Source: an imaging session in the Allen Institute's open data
# One mouse works, drinks and gives up, and its visual cortex treats the same pictures differently in each state

For 33 minutes this mouse ran on a wheel and reported nine in ten changes in a stream of pictures. Within four more minutes it had quit, and it sat through the last 23 minutes without reporting one. The pictures kept coming, so 801 excitatory neurons in four visual areas were seen handling the same eight scenes in two very different states.

Three things stand out. The anteromedial area, high in the visual hierarchy, answered a change of picture three to four times as strongly as a repeat while the mouse worked, and lost most of that advantage when it rested. Drinking the reward quietened all four areas and nearly erased the response to the next picture. And a small turn of the eye changed which cells of primary visual cortex answered a picture as much as the whole passage from work to rest did.

## The circuit and the experiment

Primary visual cortex (V1) receives the retina's signal through the thalamus and passes it to surrounding areas, including the lateromedial (LM), anterolateral (AL) and anteromedial (AM) areas. Response delays and receptive fields, the patches of the scene that cells respond to, are known to grow from V1 to AM (Siegle and colleagues, 2021).

The Allen Institute imaged 335 cells in V1, 177 in LM, 98 in AL and 191 in AM together, about 11 times a second, in a four-month-old female. Each area was sampled at one spot, near 175 and 270 micrometres deep, in layer 2/3 and towards its lower border. The cells carried the calcium indicator GCaMP6f. A calcium "event" probably marks a burst of spikes, and "response" below means the summed size of these events in the 400 ms or so after a picture appears, background firing included.

A picture flashed for 250 ms every 750 ms and repeated until another replaced it. Licking after a change earned water. Occasionally a flash was left out. The mouse had learned the task on a largely different set of pictures and had met this set in three earlier sessions.

While working, it caught 111 of 124 changes, with a median reaction time of 364 ms, and licked on 2 of 18 sham changes. It stopped after 0.84 ml of water, perhaps sated. At rest it caught none of 138 changes, its pupil was a fifth narrower and its eye opening a quarter smaller.

The cells fired sparsely, as is usual here. During work, 1.6% had an event on an ordinary repeat, meaning a flash well clear of any change or lick, and 3.6% on a change. About half the cells distinguished among the pictures, though only 15 did so in AL, where repeats barely lifted activity above background. Activity was very unequal: two cells supplied 39% of V1's response to repeats.

## AM amplifies change while the mouse works

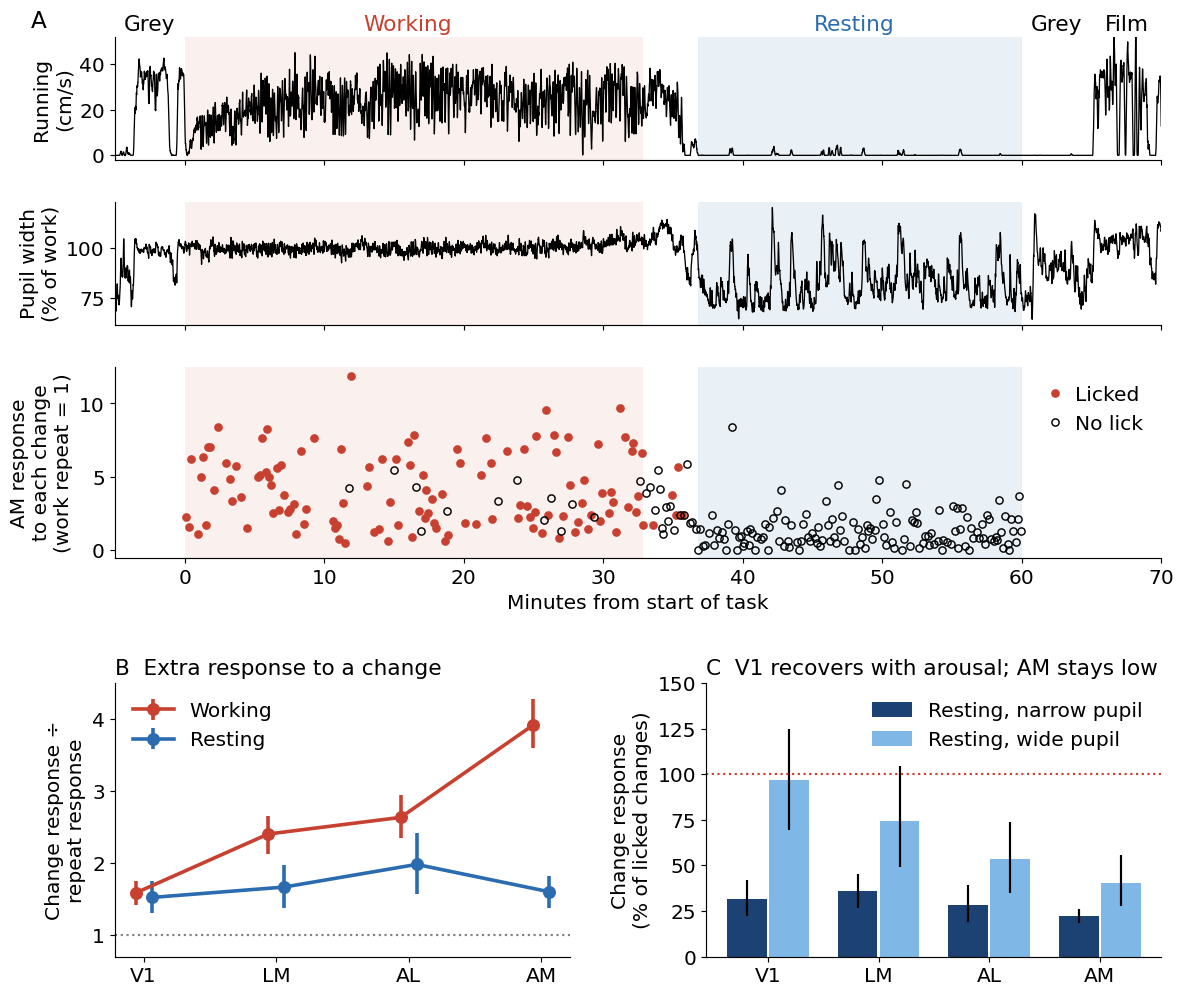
During work, the extra response to a change grew along the hierarchy (panel B; error bars in all figures are 95% intervals). A picture drew 1.6 times as much activity in V1 when it had just appeared as when it was repeating. The ratio was 2.4 in LM, 2.6 in AL and 3.9 in AM. At rest the slope was gone, with ratios of 1.5, 1.7, 2.0 and 1.6. AM kept 77% of its response to repeats but only 32% of its response to changes. Of its 191 cells, 71 fired reliably more to changes during work, and 14 at rest. The loss was not confined to AM, since such cells also dwindled in V1, from 65 to 14.

The steepness of the slope depends on the measure. Against the flash just before the change, the working ratios were 1.5 in V1 and 2.9 in AM, and at matched running speed they were 1.6 and 3.4. Counting active cells, which discounts V1's few dominant neurons, they were 2.0 and 2.7. V1's deeper cells, with a ratio of 2.2 against 1.3 nearer the surface, were close to LM and AL. AM's fall at rest appeared against either kind of repeat, and in cell counts too.

AM was not sounding a general alarm. Of its 71 change cells, 60 were selective among the pictures, so they reported which picture had arrived. Nor were they simply following the tongue. The full ratio was already present in the first 250 ms, before 98% of first licks. On 21 changes that the still-running mouse let pass, AM gave 71% of its response to a caught change. On mistaken licks to a repeat it gave 45%, against 25% for an ordinary repeat. The action mattered, but the change mattered more.

Arousal alone did not bring the signal back in full. The resting mouse had spells when its pupil approached the working width, and 32 changes fell in them. V1's response to these recovered to 97% of its size on caught changes, from 31% with a narrow pupil. AM's rose only to 40%, from 22% (panel C), although its response to repeats was back to 92%. Even on the 13 changes with the widest pupil, it reached just 54%. The cells had not faded, either. When a film began at the end of the session, the mouse was running within about six seconds, and all four areas fired more often than during the task.

A likely reading is that adaptation to the repeated picture gives every area a modest preference for change, and that a further input multiplies this preference during the task, most strongly in AM. Feedback from frontal cortex or higher-order thalamus is a guess at that input. Running and working ended almost together, so either could be what supplies it.

## Drinking nearly erases the next picture

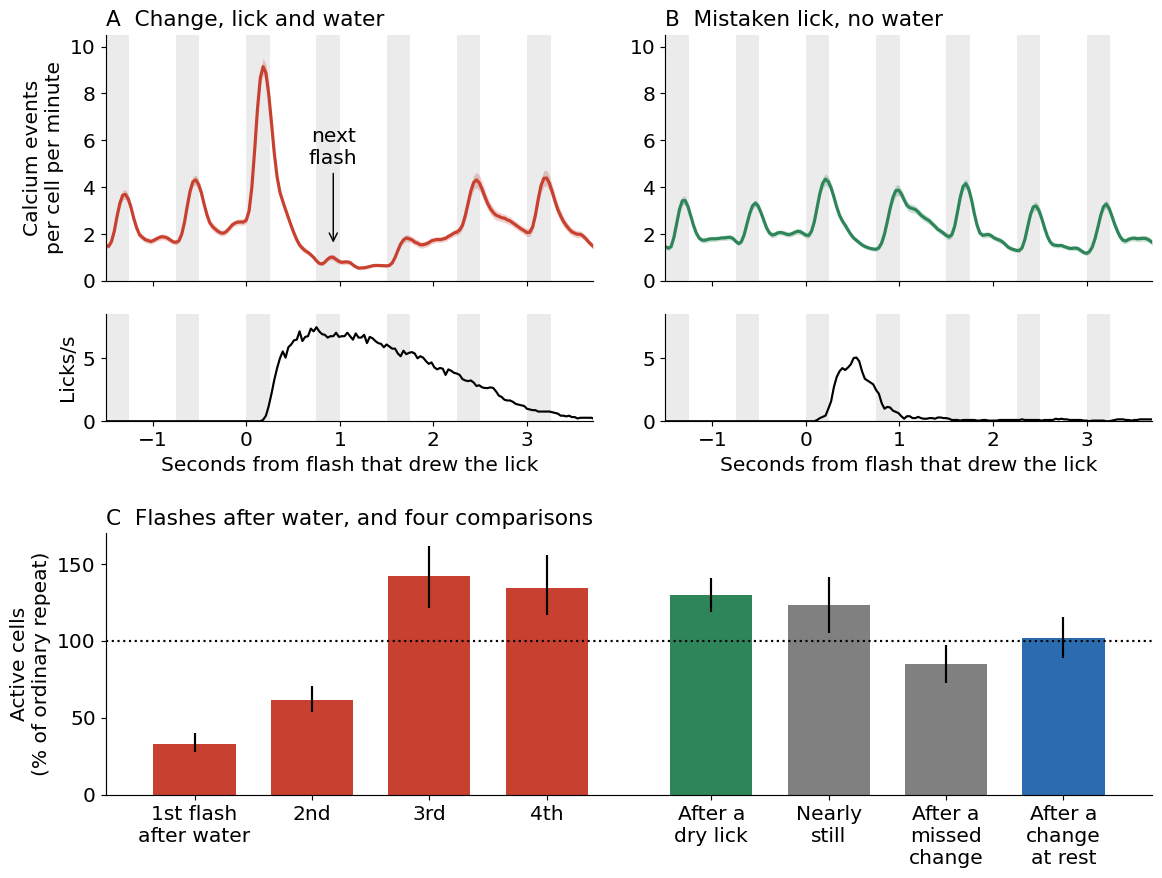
The flash after a rewarded change arrived about 400 ms after the water, and the cortex barely answered it (panel A; grey bands are flashes). Only 33% as many cells fired as on an ordinary repeat of the same picture. The figure was 27% in V1, 30% in LM, 43% in AL and 39% in AM, and the fall appeared at both depths of every area. Among 136 cells that responded well to a change, 105 lost more than half their usual response to that picture. Firing between flashes dropped by about as much.

Information was lost too, though not all of it. The population identified which of the eight pictures was showing on 95% of ordinary repeats, but on only 52% of these flashes, where chance is 12.5%.

The second flash recruited 62% of the usual number of cells, and by the third the cortex had recovered, at about the time the bout of licking ended. Recovery followed the mouse's behaviour from trial to trial. The third flash recruited 84% of the usual number if the mouse was still lapping, and 192% if it had finished, by which time it was usually running again.

Fatigue after the large change response explains little of this. Cells that had stayed silent on the change were suppressed just as much. The flash after a missed change recruited 85% of the usual number, and the flash after a change at rest 102% (panel C). Stopping to drink does not explain it, since flashes at other nearly motionless moments of work recruited 123%. The eye stayed open, and the pupil narrowed by only 2%. Brief mistaken licks, which halted the mouse for a moment and also shifted the brain slightly, were followed by no suppression (panel B).

Water and sustained lapping remain hard to separate. On the seven flashes when the mouse kept up rapid licking at a dry spout, recruitment was 57%, which hints that the movement contributes.

Electrical recordings in the same task have also found that reward suppresses more visual neurons than it excites, with suppressed cells making up 86% of the reward-modulated ones in V1 and 51% in AM ("Reward coding across mouse visual cortical areas", 2026). This session agrees. Of 21 cells that clearly fired more during drinking, 14 were in AM. Because the suppression spans areas and also affects activity between flashes, it probably comes from a shared source, such as reduced thalamic drive or widespread inhibition. It would cost the mouse little, since the picture does not change again so soon after a reward.

## A small turn of the eye changes which V1 cells respond

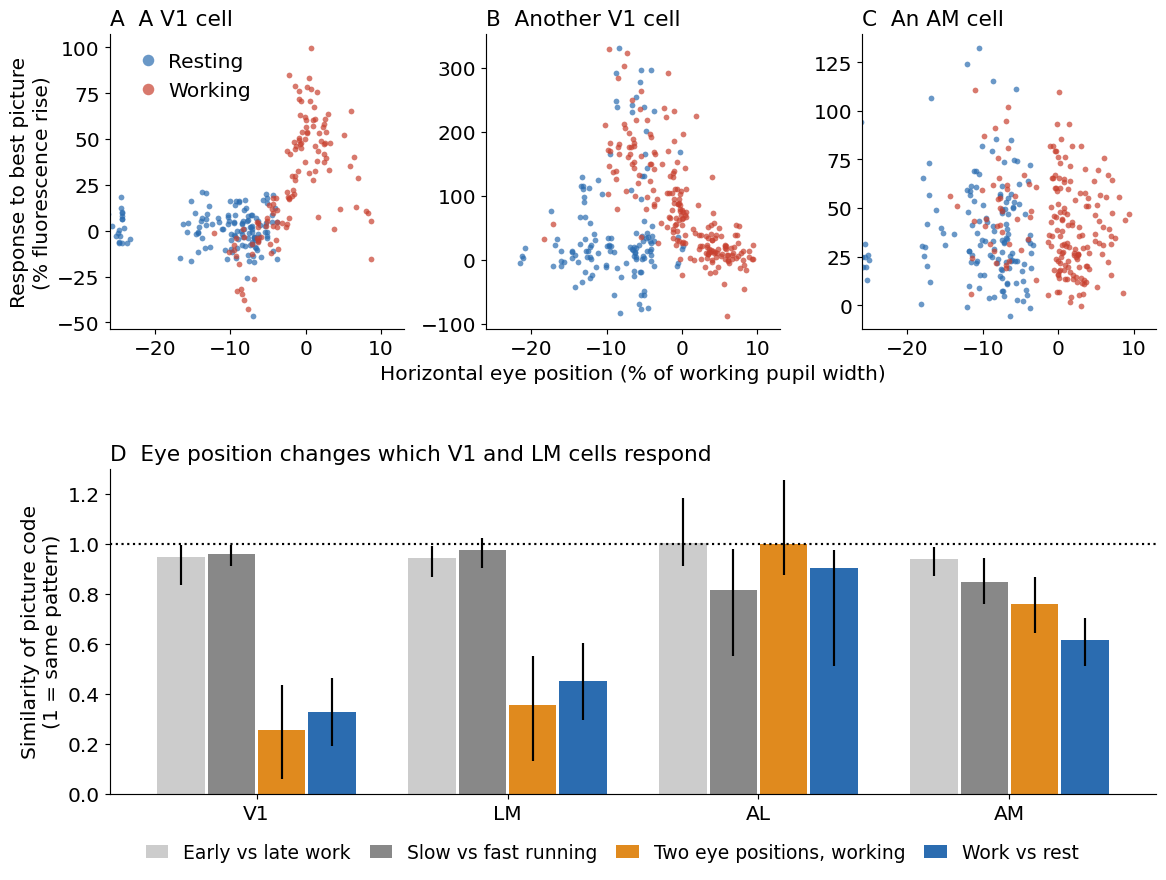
At rest, largely different V1 cells answered each picture. On a scale where 1 means the same pattern across cells and pictures, allowing for trial noise, and 0 means unrelated patterns, V1's working and resting codes scored 0.33. Slow drift was an unlikely cause, because the early and late halves of work scored 0.95. Slow and fast running scored 0.96.

It would be easy to conclude that motivation remaps V1. But the resting eye also pointed in a slightly different direction, and the working eye wandered enough to test what that does. Two groups of working flashes had nearly the same pupil size and running speed, but eye positions that differed by an eighth of the pupil's width, perhaps 5 to 10 degrees. V1's codes at the two positions scored only 0.25, and LM's 0.36 (panel D). AM's scored 0.76. AL's scored 1.0, though on few selective cells. When the most active cells are allowed to dominate, V1's scores for eye position and for rest both rise to about 0.5.

Single cells show why. One V1 cell answered its picture only within a narrow band of eye positions, which the resting eye rarely reached (panel A). Another did best where the first was silent (panel B). The AM cell in panel C responded across the range. These are clear examples, and AM was not immune: eye position affected 62% of picture-selective cells in V1 and 45% in AM. The consequences differed sharply, however. A readout trained to name the picture at one eye position fell from 84% to 46% correct at the other when it used V1, but only from 70% to 63% when it used AM.

A turn of the eye slides the picture across the retina, so no cell need have changed its preferences. The difference between areas probably reflects receptive field size, although the fields were not mapped here. A few degrees can carry an edge out of a small V1 field while leaving it inside a large AM field. These AM cells thus offered a steadier description of the scene to an animal that did not hold its gaze.

Yet horizontal eye position explains only part of the change at rest. Matching it between work and rest raised V1's score from 0.33 to just 0.47. Vertical position, the lowered eyelid and a real effect of brain state could each supply the remainder. Gaze also does not explain AM's lost change signal, which stayed at full strength in the working mouse when the eye pointed near its resting direction.

## The resting cortex answers late, in waves

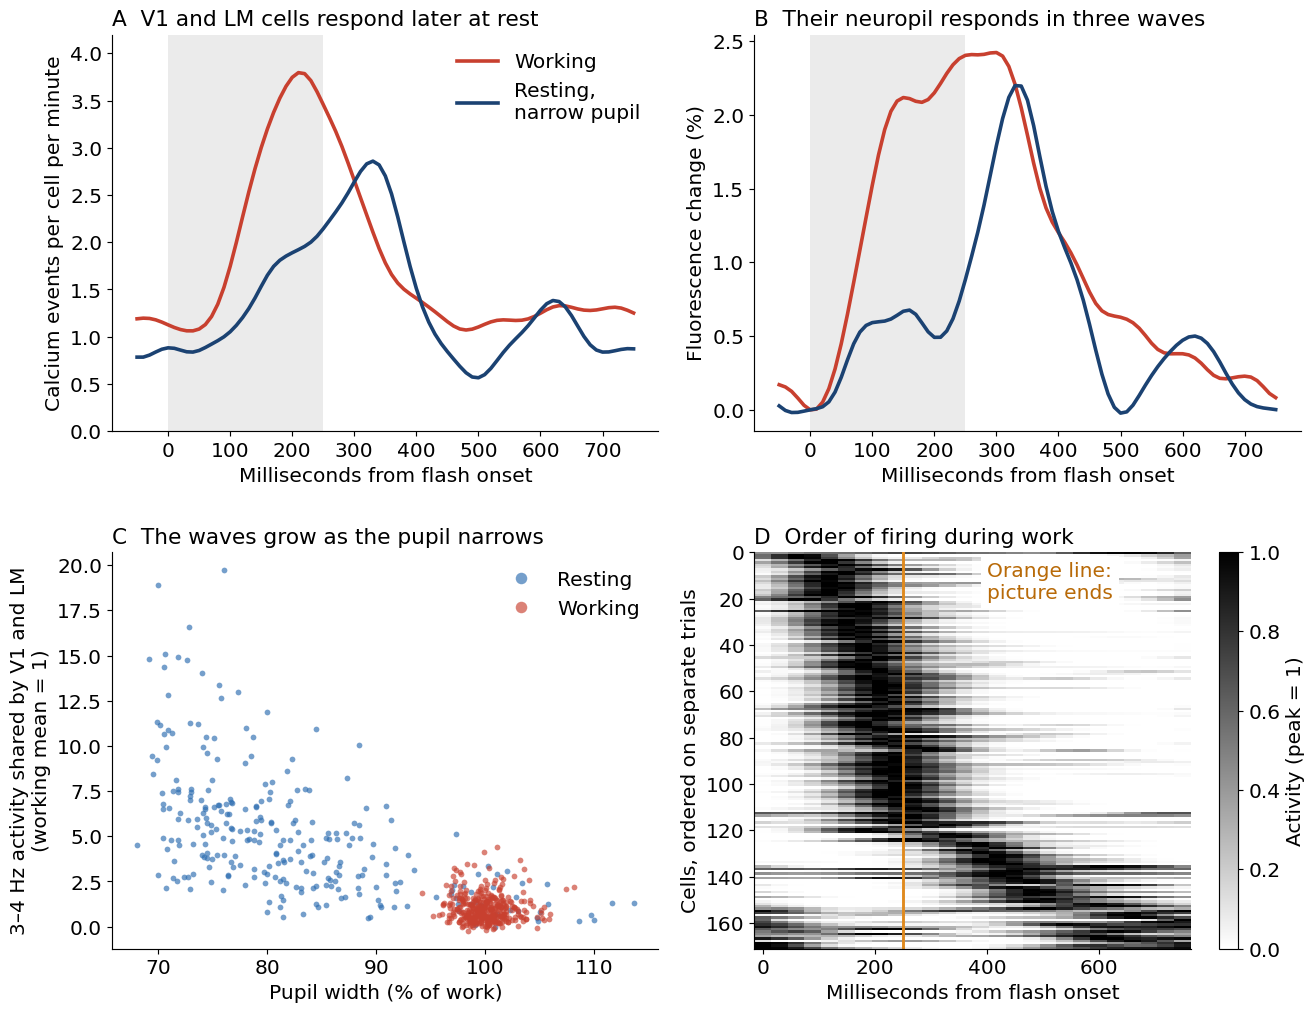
Rest changed when cells fired. During work, V1 and LM activity rose promptly and peaked about 210 ms into the flash. At rest with a narrow pupil, the early response was weak and the peak came at 330 ms, after the picture had gone (panel A). A trough followed near 500 ms and another small peak near 620 ms. The neuropil, the mesh of axons and dendrites around the cells, showed a large wave at 330 ms between small ones at about 160 and 620 ms (panel B). AM showed a similar sequence, and AL only a faint one.

The areas rose and fell together. Fluctuations at 3 to 4 Hz shared by the neuropil of V1 and LM had about five times as much power at rest as during work. They tracked arousal within the rest period, growing as the pupil narrowed (correlation −0.66, panel C). When the pupil widened, the response peak moved back to 230 ms in V1 and 260 ms in LM, although the mouse still ignored the task. Timing thus followed arousal, which AM's change signal did only in part. Sideways movement of the brain did not grow with the waves.

Mouse visual cortex is known to produce a 3 to 5 Hz rhythm that stimuli can trigger and that lowers its responsiveness (Einstein and colleagues, 2017). The rhythm has been tied to the loop between cortex and thalamus (Nestvogel and McCormick, 2022). The waves here may reflect that loop, with each flash provoking inhibition and then a rebound. But the largest wave could simply be a response to the picture's disappearance. About half of the resting power was locked to the flash schedule, which itself favours 4 Hz, and the remainder spread across frequencies without forming a distinct rhythm. On a steady grey screen with an equally narrow pupil, about a third of the power remained, so the flashes did not create all of it.

## A second set of cells carries the picture into the gap

During work, cells fired in a repeatable order (panel D above). Among 172 well-driven, picture-selective cells, peak times in separate sets of trials correlated at 0.78. Of these, 124 peaked during the flash or just after it, typically at 210 ms. Another 44, about a quarter, consistently peaked in the grey interval, typically at 480 ms and in some cases just before the next flash. Late cells occurred in all four areas, including 16 of 71 in V1 and 17 of 54 in AM.

During the grey screen, the cortex therefore still held a trace of the picture. In the last part of the gap, V1 identified the preceding picture on 41% of trials, against 12.5% by chance and 85% during the flash. This was a different pattern from the flash response: a readout trained on the flash managed only 17% in the gap, which also argues against lingering calcium as the explanation.

The trace was short-lived. When an omitted flash lengthened the gap, the late cells faded on average, and V1's accuracy fell to 23% about a second after the picture ended. At rest it was 23% even in the normal gap, though the flash itself was then also harder to read, at 62%. These cells are probably released when their picture disappears, through offset-driven input or rebound from inhibition. The mouse must compare pictures across this gap, but nothing here shows that it uses them to do so.

## A missing flash shows up mainly in the next response

Omissions themselves moved only a handful of cells. During work, 8 of 801 fired reliably more during an omission than to the flash before it, where chance would give about one. Even these fired on fewer than a quarter of omissions. This matches earlier work in the same task, where omissions of familiar pictures drove inhibitory VIP neurons and left excitatory cells mostly quiet (Garrett and colleagues, 2020). The final end of the flashes was uneventful. Thirty-seven cells, half of them in LM, became unusually active over the next 40 seconds, but other stretches of rest produced up to 34 such cells.

The larger effect of an omission came one flash later. In the working mouse, the returning picture recruited 1.4 times as many cells as the flash before the gap, and 1.8 times as many as an ordinary repeat. The increase appeared in all four areas and on trials without a lick. The mouse was sometimes fooled, licking at 29% of these flashes against 9% of other repeats. At rest the same two ratios were about 1.1 and 1.2, so the boost looked weaker but may not have vanished.

Recovery from adaptation during the longer pause is the simplest mechanism, perhaps amplified during work as the response to a change is. Another guess is that VIP neurons, active during the omission, lift inhibition from the excitatory cells just as the picture returns. No inhibitory cells were recorded here, however, and in the earlier study VIP neurons did little during omissions of novel pictures. This mouse's pictures were still fairly new.

## What this session adds

In this mouse, what looked like a single switch from attentive to idle came apart into several effects. Arousal went with the strength and timing of V1's response. Eye position strongly affected which V1 cells took part. Something that accompanied working or running, beyond a wide pupil, sustained AM's emphasis on change. Drinking briefly suppressed activity in all four areas. These are associations from one animal that quit once, and the mechanisms offered for them remain to be tested.

